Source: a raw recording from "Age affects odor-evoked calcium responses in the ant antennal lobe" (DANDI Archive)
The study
The authors image calcium in the antennal lobe of living clonal raider ants (Ooceraea biroi) given general odorants, alarm pheromones or paraffin oil solvent, and ask whether odour coding differs between ants about two weeks old (nurse-like) and two months old (forager-like).

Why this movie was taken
It is one of many recordings across ages, odours and concentrations (3% or 48%), not chosen for what it shows. This is a 61-day-old worker given 48% 4-methyl-3-heptanone, an alarm pheromone, triggered from 2.4 to 7.4 s. GCaMP6s in Orco-positive olfactory sensory neurons reports calcium in their axons in the glomeruli. Right antennal lobe; up is lateral, right is anterior, though the picture may be rotated or mirrored. Top row: mean of 4 planes 25-70 µm deep; bottom: 4 planes 85-130 µm deep; glomeruli elsewhere are missed. Left: fluorescence, contrast set separately for each row. Right: change from the mean of the first 3 volumes (dark grey none, brighter a rise, black a fall). Two-photon, 40 volumes 1.21 s apart, 0 to 47.18 s; 0.385 µm per pixel. Planes are aligned in x and y only; depth shifts can cause flicker or mottling, and bleaching, slow dimming; neither is corrected.

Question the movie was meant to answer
Does calcium in the glomeruli change around the odour, and if so where, when and for how long?

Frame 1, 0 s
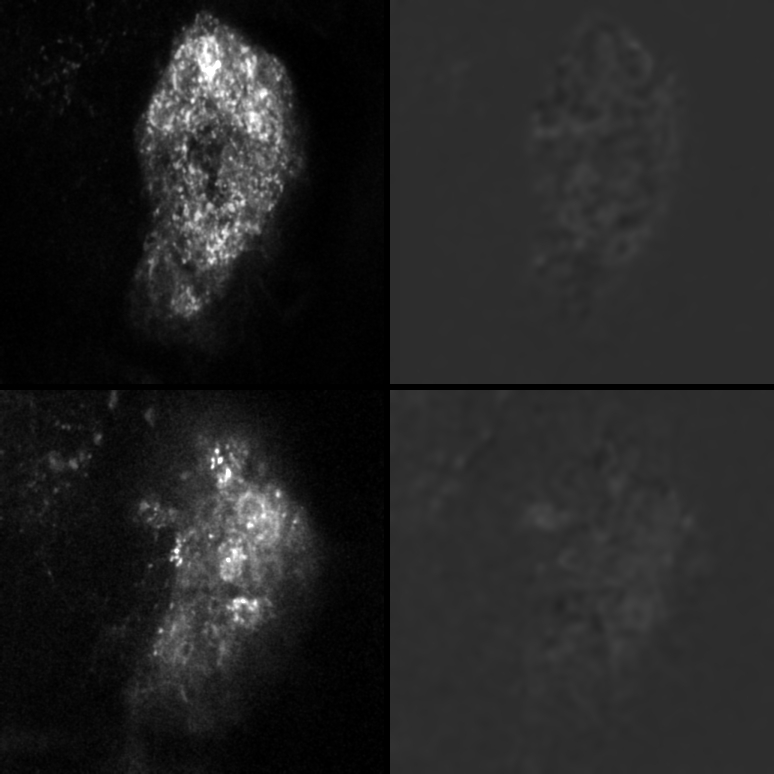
The sensory axons filling this ant's right antennal lobe are at rest, awaiting an alarm signal. Olfactory neurons in the antenna send their axons here, where endings that share a receptor type generally converge on one glomerulus and pass their activity to projection neurons and local interneurons. Ants have an enlarged set of odorant receptors, which work with the co-receptor Orco, and roughly 500 glomeruli are known in this species. When an odorant opens these channels, spikes reach the terminals and calcium enters, driving transmitter release and brightening GCaMP6s. Only this sensory input is reported, not the downstream neurons.

Resting GCaMP6s fluorescence already outlines the densely packed terminals in the shallower planes, around a darker centre that is probably core neuropil with few labelled endings. Deeper, rounded patches, probably individual glomeruli, stand out from dimmer tissue. Brightness here mixes indicator amount with resting calcium, so it does not rank activity. The change maps are nearly flat, with faint mottling and one slightly raised deep patch at the lobe's edge, within what small fluctuations or depth shifts could produce. This volume also helps define the baseline. The test is whether 4-methyl-3-heptanone excites a few glomeruli, as earlier work in this species suggests, or many.

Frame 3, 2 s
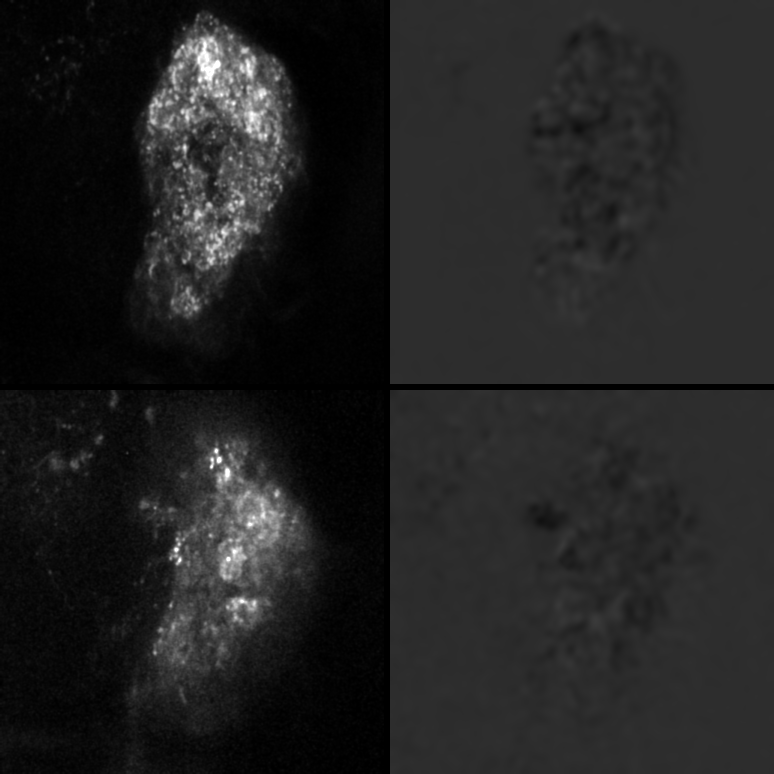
The sensory terminals are still without any visible odour response, as expected when the valve is only just being triggered and the odour must still reach the antenna, open receptor channels and send spikes to the lobe. Instead, GCaMP6s has dimmed slightly at both depths, with no glomerulus brightening clearly. These three volumes are themselves the baseline, so their changes must cancel: the faint excess at 0 s and the faint deficit now describe one small downward drift.

The deep patch at the lobe's edge that looked raised at 0 s is now the darkest spot, and its fluorescence is visibly weaker. A fall in resting calcium could do this, but a slight depth shift that moves those endings out of the sampled planes, plus some bleaching, is the likelier cause, because the dimming is spread across the lobe. It sets the noise level: a real response should be larger, confined to particular glomeruli and sustained over several volumes.

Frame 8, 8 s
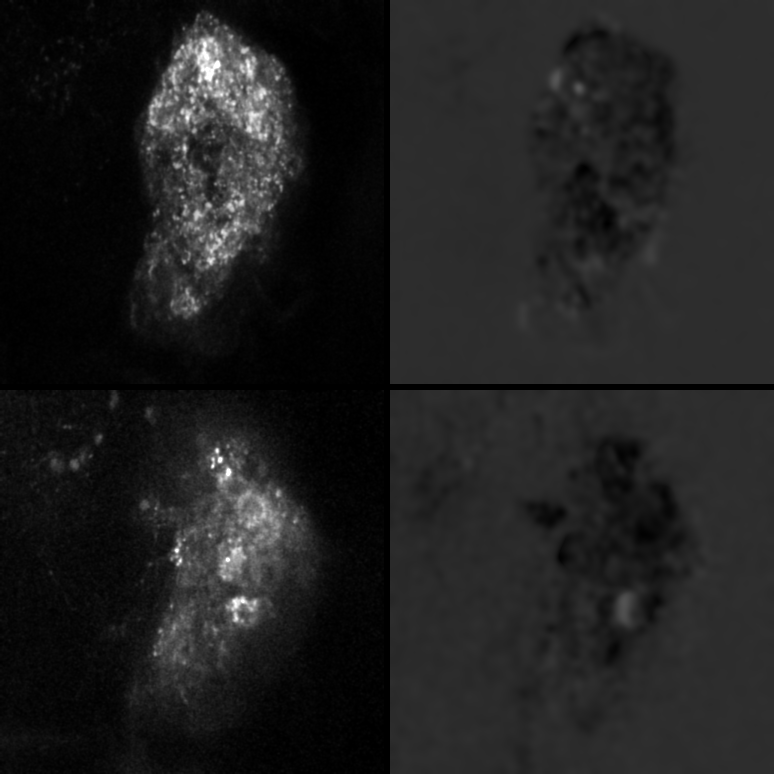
Several small groups of sensory terminals begin to brighten together, the first sign of an alarm-pheromone response. One deep group, probably a single glomerulus, rises faintly at 6 to 7 s and clearly at 8 s. In the shallower planes two small groups near the lateral edge rise just as early and as strongly (by more than a third at 8 s), and a dim strip at the medial edge starts to appear. If this is calcium entry, neurons carrying a few receptor types are being driven. The onset, about 4 s after the trigger, is slow for a sensory neuron, so most of the delay is probably odour travel to the antenna.

Tissue movement could add to these gains, because the deep glomerulus brightens more on one side. But the texture of the rest of the lobe does not change abruptly as the groups rise, so a sudden depth jump is unlikely to explain several separate rises at once.

The surrounding terminals had begun dimming before these rises and keep dimming smoothly, by about a tenth at 8 s. Bleaching with a little drift probably explains most of it; presynaptic inhibition by local interneurons could add to it, but cannot be separated here.

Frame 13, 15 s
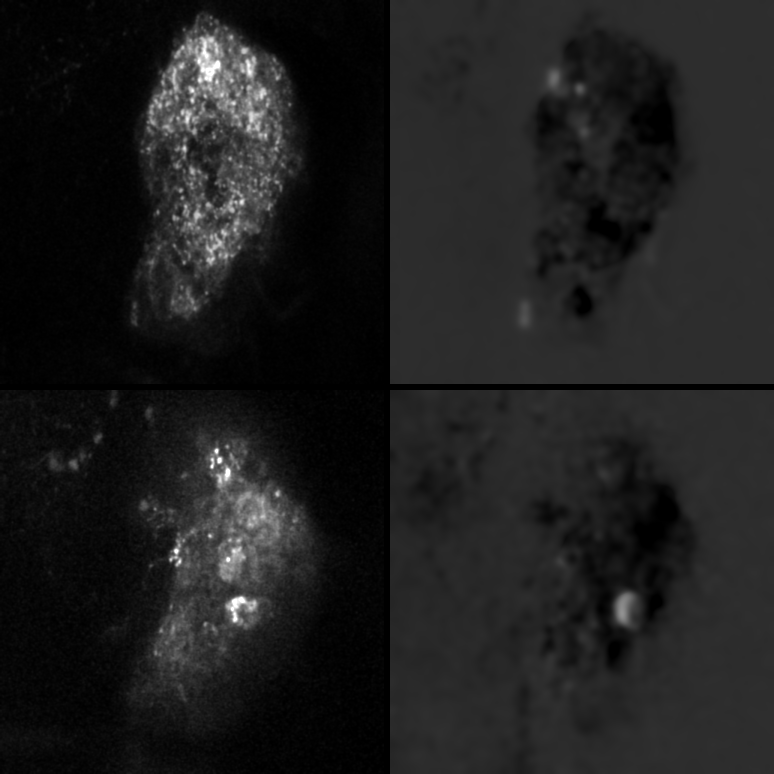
The pheromone response reaches its plateau in a few places at once. GCaMP6s in the deep glomerulus climbs quickly from 8 to 11 s and then holds to 15 s, about a third above baseline, or over half once the dimming of the surrounding lobe is allowed for. The two shallow lateral groups climb over the same seconds and level off too, and the dim medial strip of endings keeps rising to about 14 s. A shared start a few seconds after the trigger fits odour-driven calcium entry better than drift, and few responding sites among many silent ones fit the sparse alarm-pheromone coding reported in this species.

The signals outlast the 7.4 s valve closing, which could mean lingering odour, continued firing or slow calcium clearance. In fly sensory neurons, strong odour pulses also leave firing that outlasts the pulse (PMC4994068).

The deep rise is strongest in a crescent on one side, with darkening just beyond it. Terminals may be unevenly packed in this section, or a slight displacement may add to a real response.

The rest of the lobe dims smoothly with no change at odour offset, so inhibition remains unsupported.

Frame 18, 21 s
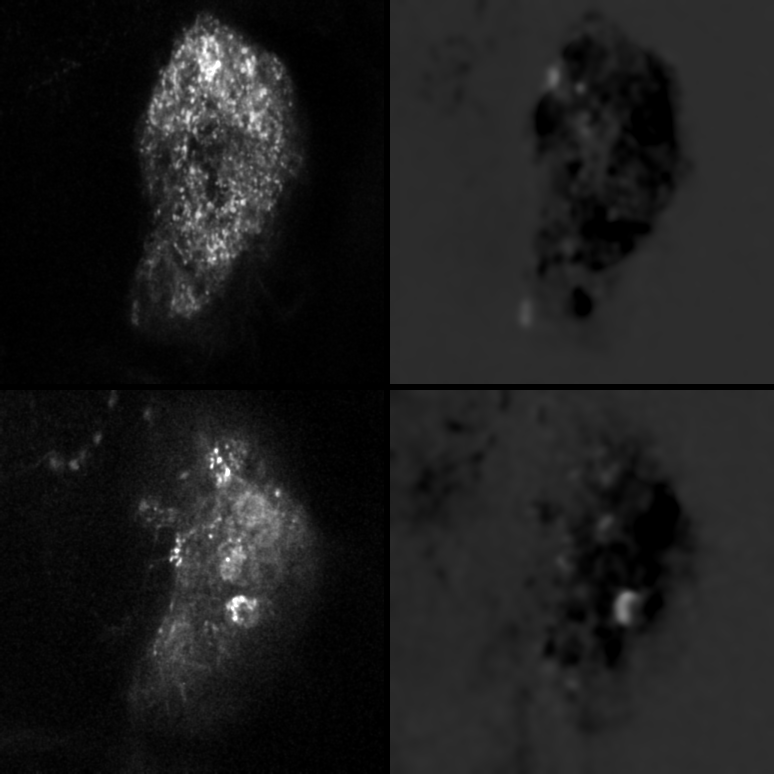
The responding terminals have not returned to rest: GCaMP6s in the deep glomerulus is still about a quarter above baseline at 21 s, over 13 s after the valve closed, only slightly below its plateau. The shallow lateral groups hold their level and the medial strip is just past its peak. GCaMP6s usually decays within a few seconds once calcium is cleared, so slow indicator decay is unlikely to explain this alone. These sensory neurons are probably still firing, perhaps because 4-methyl-3-heptanone lingers at the antenna or their receptors remain active.

The excess in the deep glomerulus has narrowed to a crescent along one side, while the other side is back at baseline in plain brightness. The whole lobe has dimmed by about a sixth, so part of this narrowing is bleaching cutting into a weaker gain; displacement may contribute. A depth shift that never reversed is less likely, because the pattern of terminals elsewhere is stable.

From about 18 s beads on a thin deep fibre, probably an axon, also begin to brighten, well after the odour. They are too small and too late to count as a second responding glomerulus.

Elsewhere terminals keep dimming without any recovery, which fits bleaching and drift better than brief inhibition.

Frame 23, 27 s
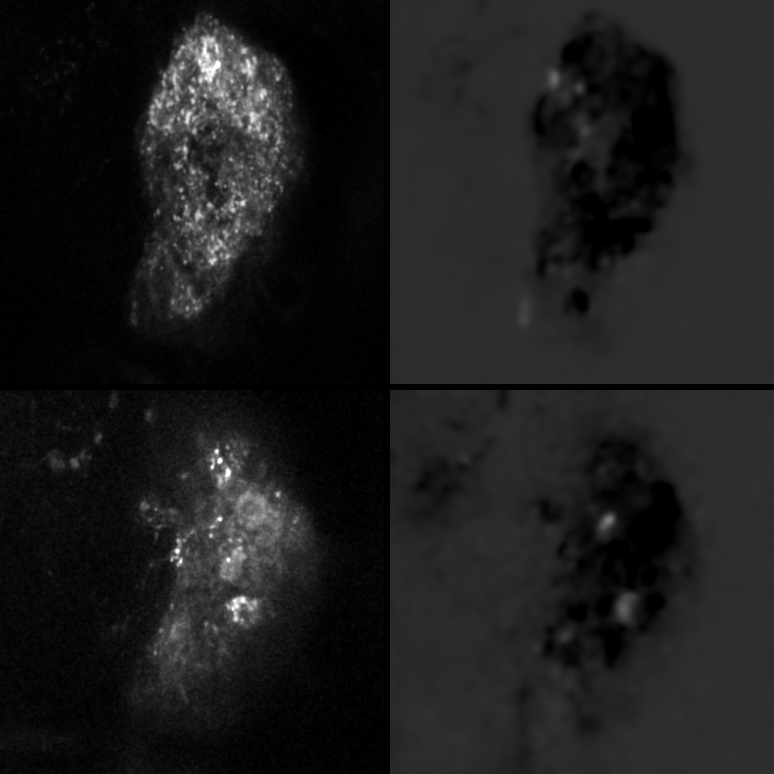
The deep glomerulus is now slowly losing its signal: GCaMP6s in its terminals falls from about a quarter to an eighth above baseline over 21 to 27 s, nearly 20 s after the valve closed. Lobe-wide dimming accounts for some of this fall; compared with the rest of the lobe, the glomerulus keeps nearly three quarters of its peak. A gradual fall fits sensory neurons whose firing wanes as pheromone clears or receptors adapt. The medial strip also fades, while the shallow lateral groups hold their level, so the sites differ in time course.

Meanwhile two neighbouring beads on the thin deep fibre brighten together, the stronger to more than three times its earlier level. They are probably swellings of one axon rather than a glomerulus. They began to brighten 10 to 12 s after odour offset, so this is not the early response seen elsewhere. Drift of this stretch of fibre into focus is likely, since a very thin structure needs only a small shift; spontaneous or late firing remains possible, because the lobe around it shows no matching jump.

The other terminals remain dim, with no rebound to suggest release from inhibition.

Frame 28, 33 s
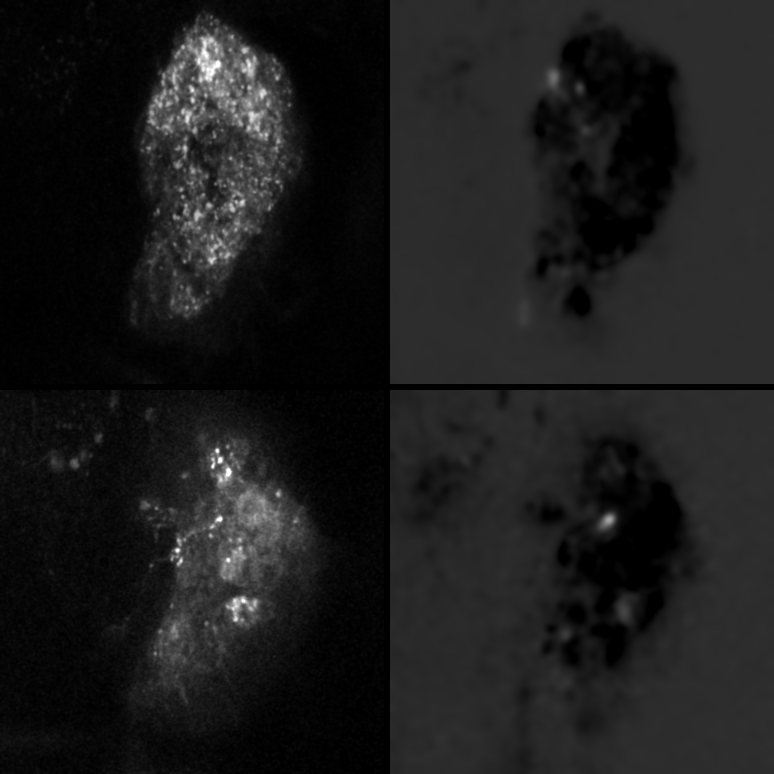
The deep glomerulus keeps losing signal gradually, and by 33 s its mean GCaMP6s is back near baseline about 25 s after the valve closed, with only a faint crescent still above it. The lobe as a whole has dimmed by over a fifth, however, so this glomerulus still stands more than a quarter above what its neighbours' loss predicts, about half of its peak. A rise within seconds followed by a decline over about 20 s fits sensory firing that outlasts the pulse and then wanes. The medial strip follows a similar decline, while the shallow lateral groups stay near their plateau, either through longer-lasting calcium or because displacement contributes there.

The beaded axon now carries the largest local increase in the deeper planes, about four times its early brightness. Only the two beads and the short stretch joining them have brightened; the rest of the fibre toward the bright cluster at the lobe's edge was already traceable and has hardly changed. That could be one stretch tilting into focus or calcium confined to it, and the movie does not separate these.

The other terminals stay dim.

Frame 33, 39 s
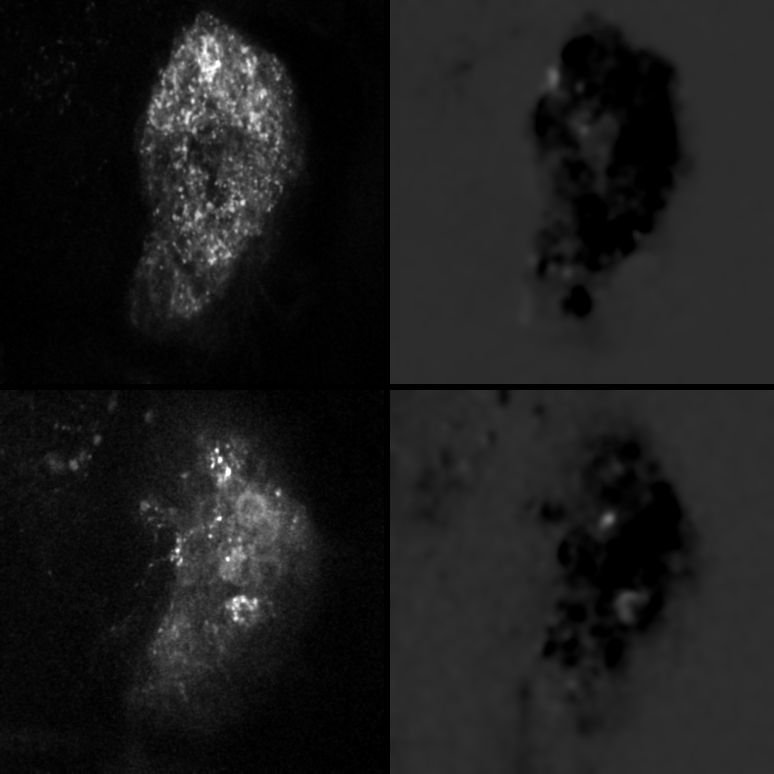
The deep glomerulus flickers around its slow decline: GCaMP6s in its terminals is slightly up at 35 to 36 s, drops sharply for one volume at 38 s and returns at 39 s as a hooked crescent, about 31 s after the valve closed. Renewed bursts in the sensory neurons are possible, but a small patch nearer the medial end does roughly the opposite, showing at 33, 34 and 38 s and fading at 36 and 39 s. The fine texture of the shallower terminals also changes more at 38 to 39 s than in most other volumes. Opposite changes in separate endings, at the moment the wider tissue shifts, are what rocking in depth would produce. Such flicker lasts one volume, so it does not account for the smooth fall over the preceding 20 s. Against the dimming lobe, the glomerulus still holds more than half of its peak at 39 s.

The beads on the thin axon fade by over a tenth after 34 s, while the rest of the fibre looks much the same. The shallow lateral groups remain near their plateau. The other terminals remain dim, with no new glomerulus recruited.

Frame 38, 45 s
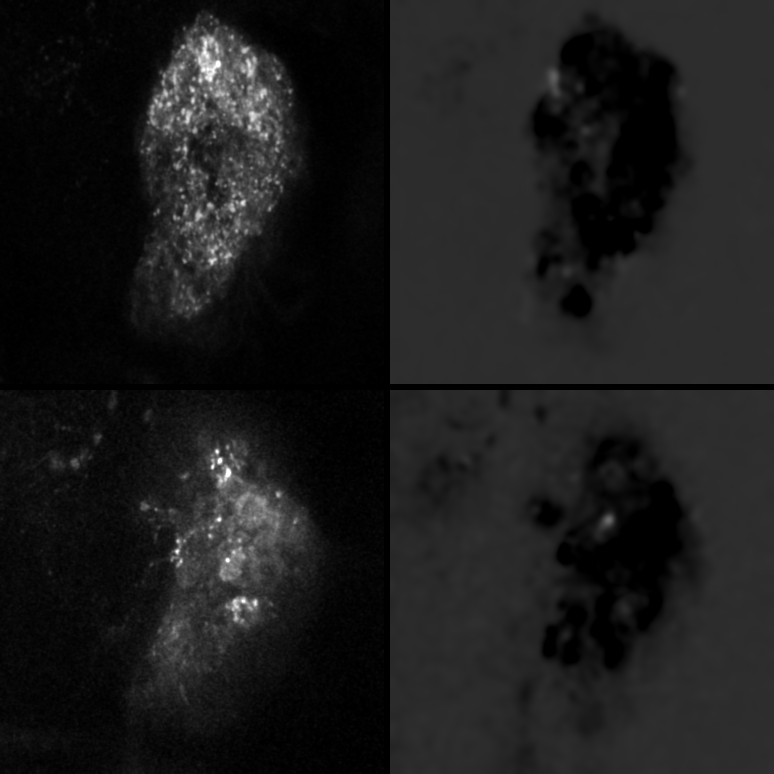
The deep glomerulus continues its slow decline with small flickers: GCaMP6s in its terminals is weakly raised at 39 to 40 s, weaker at 41 to 42 s, slightly up at 44 s and at or below its starting brightness at 45 s, about 37 s after the valve closed. Because the rest of the lobe has lost about a quarter of its signal, this still leaves the glomerulus roughly a fifth above its neighbours' course, about a third of its peak. The steady fall fits sensory neurons whose firing is fading. The flickers are only a few percent and could be rocking of the tissue or brief bursts; the small patch nearer the medial end is faintest, not brightest, at 45 s, so the opposite swings of earlier volumes do not continue clearly.

The medial strip fades along a similar course, while the shallow lateral groups stay high relative to their surroundings. The beaded axon keeps most of its local excess, so it is neither drifting out of focus quickly nor returning promptly to rest.

Other terminals remain below baseline with no recovery, as bleaching plus a lasting shift would leave them.

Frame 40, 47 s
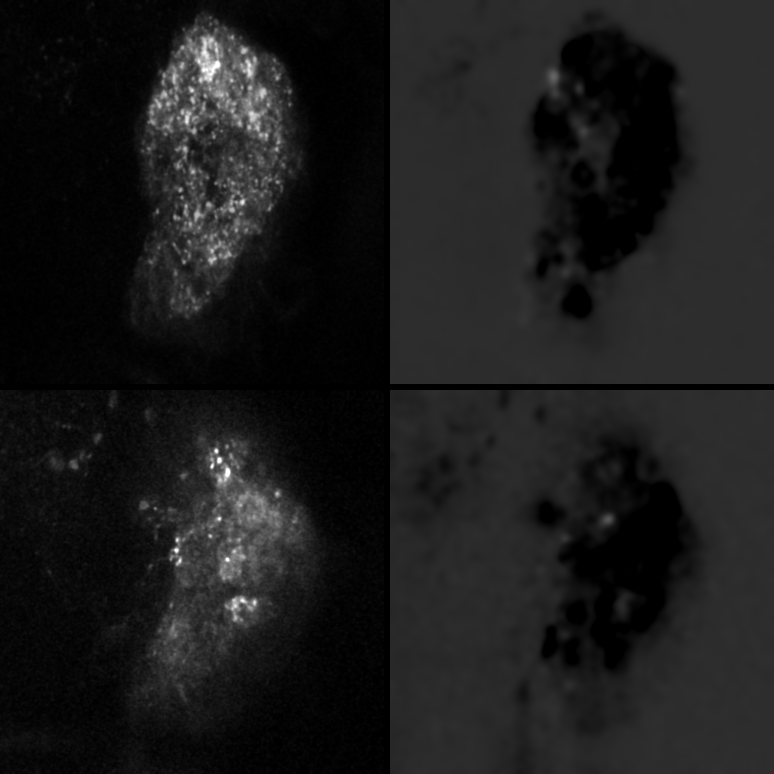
The sensory axons end the recording without a new odour response, about 40 s after the valve closed. The deep glomerulus is slightly below its starting brightness but still about a fifth above what the dimming of its neighbours predicts; its changes between 46 and 47 s are only a few percent and carry no clear event. The beaded axon loses about a fifth of its brightness after 45 s. The shallow lateral groups remain raised, and the medial strip has lost more than half of its gain.

Overall, a few groups of terminals, one deep glomerulus and small shallow groups at the lateral and medial edges, probably received odour-driven calcium from about 6 to 7 s, fitting sparse coding of 4-methyl-3-heptanone. In a second recording of this ant with the same odour, matching places at the lateral edge, the medial edge and (more weakly) the deep glomerulus rose at the same time; with propionic acid these stayed flat while others rose. Another old worker given the pheromone shows one deep glomerulus with nearly the same slow rise and decline. Duration is therefore probably tens of seconds in the deep glomerulus and medial strip, while the lasting lateral signal may include displacement. Without a solvent recording or young ants, an odour-free effect cannot be fully excluded and age cannot be judged.

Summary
Olfactory neurons in the ant's antenna detect odorants through receptors working with Orco and send spikes along axons to glomeruli in the antennal lobe. There, calcium enters their terminals and drives transmitter release onto projection neurons and local interneurons; GCaMP6s reports only this input. At 0 s the terminals were at rest, densely packed in shallower neuropil and forming rounded patches deeper. From 2 s, before any visible response, most terminals began to dim, and by 47 s they had lost about a quarter of their signal, probably through bleaching with some drift. A few groups did the opposite. One deep glomerulus, two small shallow groups at the lateral edge and a dim strip at the medial edge all began to rise at 6 to 7 s; the deep and lateral groups were near plateau by 11 s and the strip by about 14 s. The deep glomerulus and the medial strip then declined slowly, to about a third of their peak by 45 to 47 s when bleaching is allowed for, while the lateral groups stayed raised. A flicker at 38 to 39 s coincided with tissue rocking. Two beads on a thin deep axon brightened separately, from about 18 s to a peak near 33 s. Odour-driven calcium entry in a few terminal groups is probable; the bead signal and the lasting lateral signal are less certain.

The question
The movie answers partly. Calcium probably rose in one deep glomerulus and at small shallow sites at the lateral and medial edges, starting about 4 s after the valve was triggered and reaching a plateau by 11 to 15 s. The deep glomerulus gained about a third in brightness, or over half relative to the dimming lobe. The main evidence is the shared onset at separate sites while the texture of the lobe stayed stable. In a second recording of this ant with the same odour, matching sites rose at the same time, the deep one more weakly; they stayed flat with propionic acid, which raised others. Duration is probably tens of seconds: half of the deep response remained at about 30 s and about a third at the end, and another old worker shows a deep glomerulus with nearly the same course. The lopsided deep gain and the non-decaying lateral signal may include displacement. The widespread dimming began before the response, did not recover and also occurs with other odours, so it is not good evidence of inhibition. There is no solvent comparison and no young ant here, so an effect of age cannot be judged.

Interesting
1. The deep responding glomerulus and a neighbour appear as hollow rings throughout. Sensory terminals may occupy mainly the rim, as in honeybee glomeruli, leaving the core to other neurons. Moderately sure; label sensory and projection neurons together in fixed, finely sectioned lobes.

2. Two beads on one axon brighten together from 10 to 12 s after the valve closes, to about four times their earlier level, while the rest of the fibre hardly changes. A stretch of fibre tilting into focus is likely; late or spontaneous firing of a single fibre would be more surprising. Low confidence in activity; repeat with solvent, a calcium-insensitive second label and faster, finer depth sampling.

3. Dimming is uneven, deepest along one lobe edge and weaker near the dark shallow core (27 to 47 s). Tilt of the tissue is probable, with bleaching; a regional fall in resting calcium is possible. Low confidence in the latter; compare no-odour recordings with the second label, then block GABA receptors to test for presynaptic inhibition.

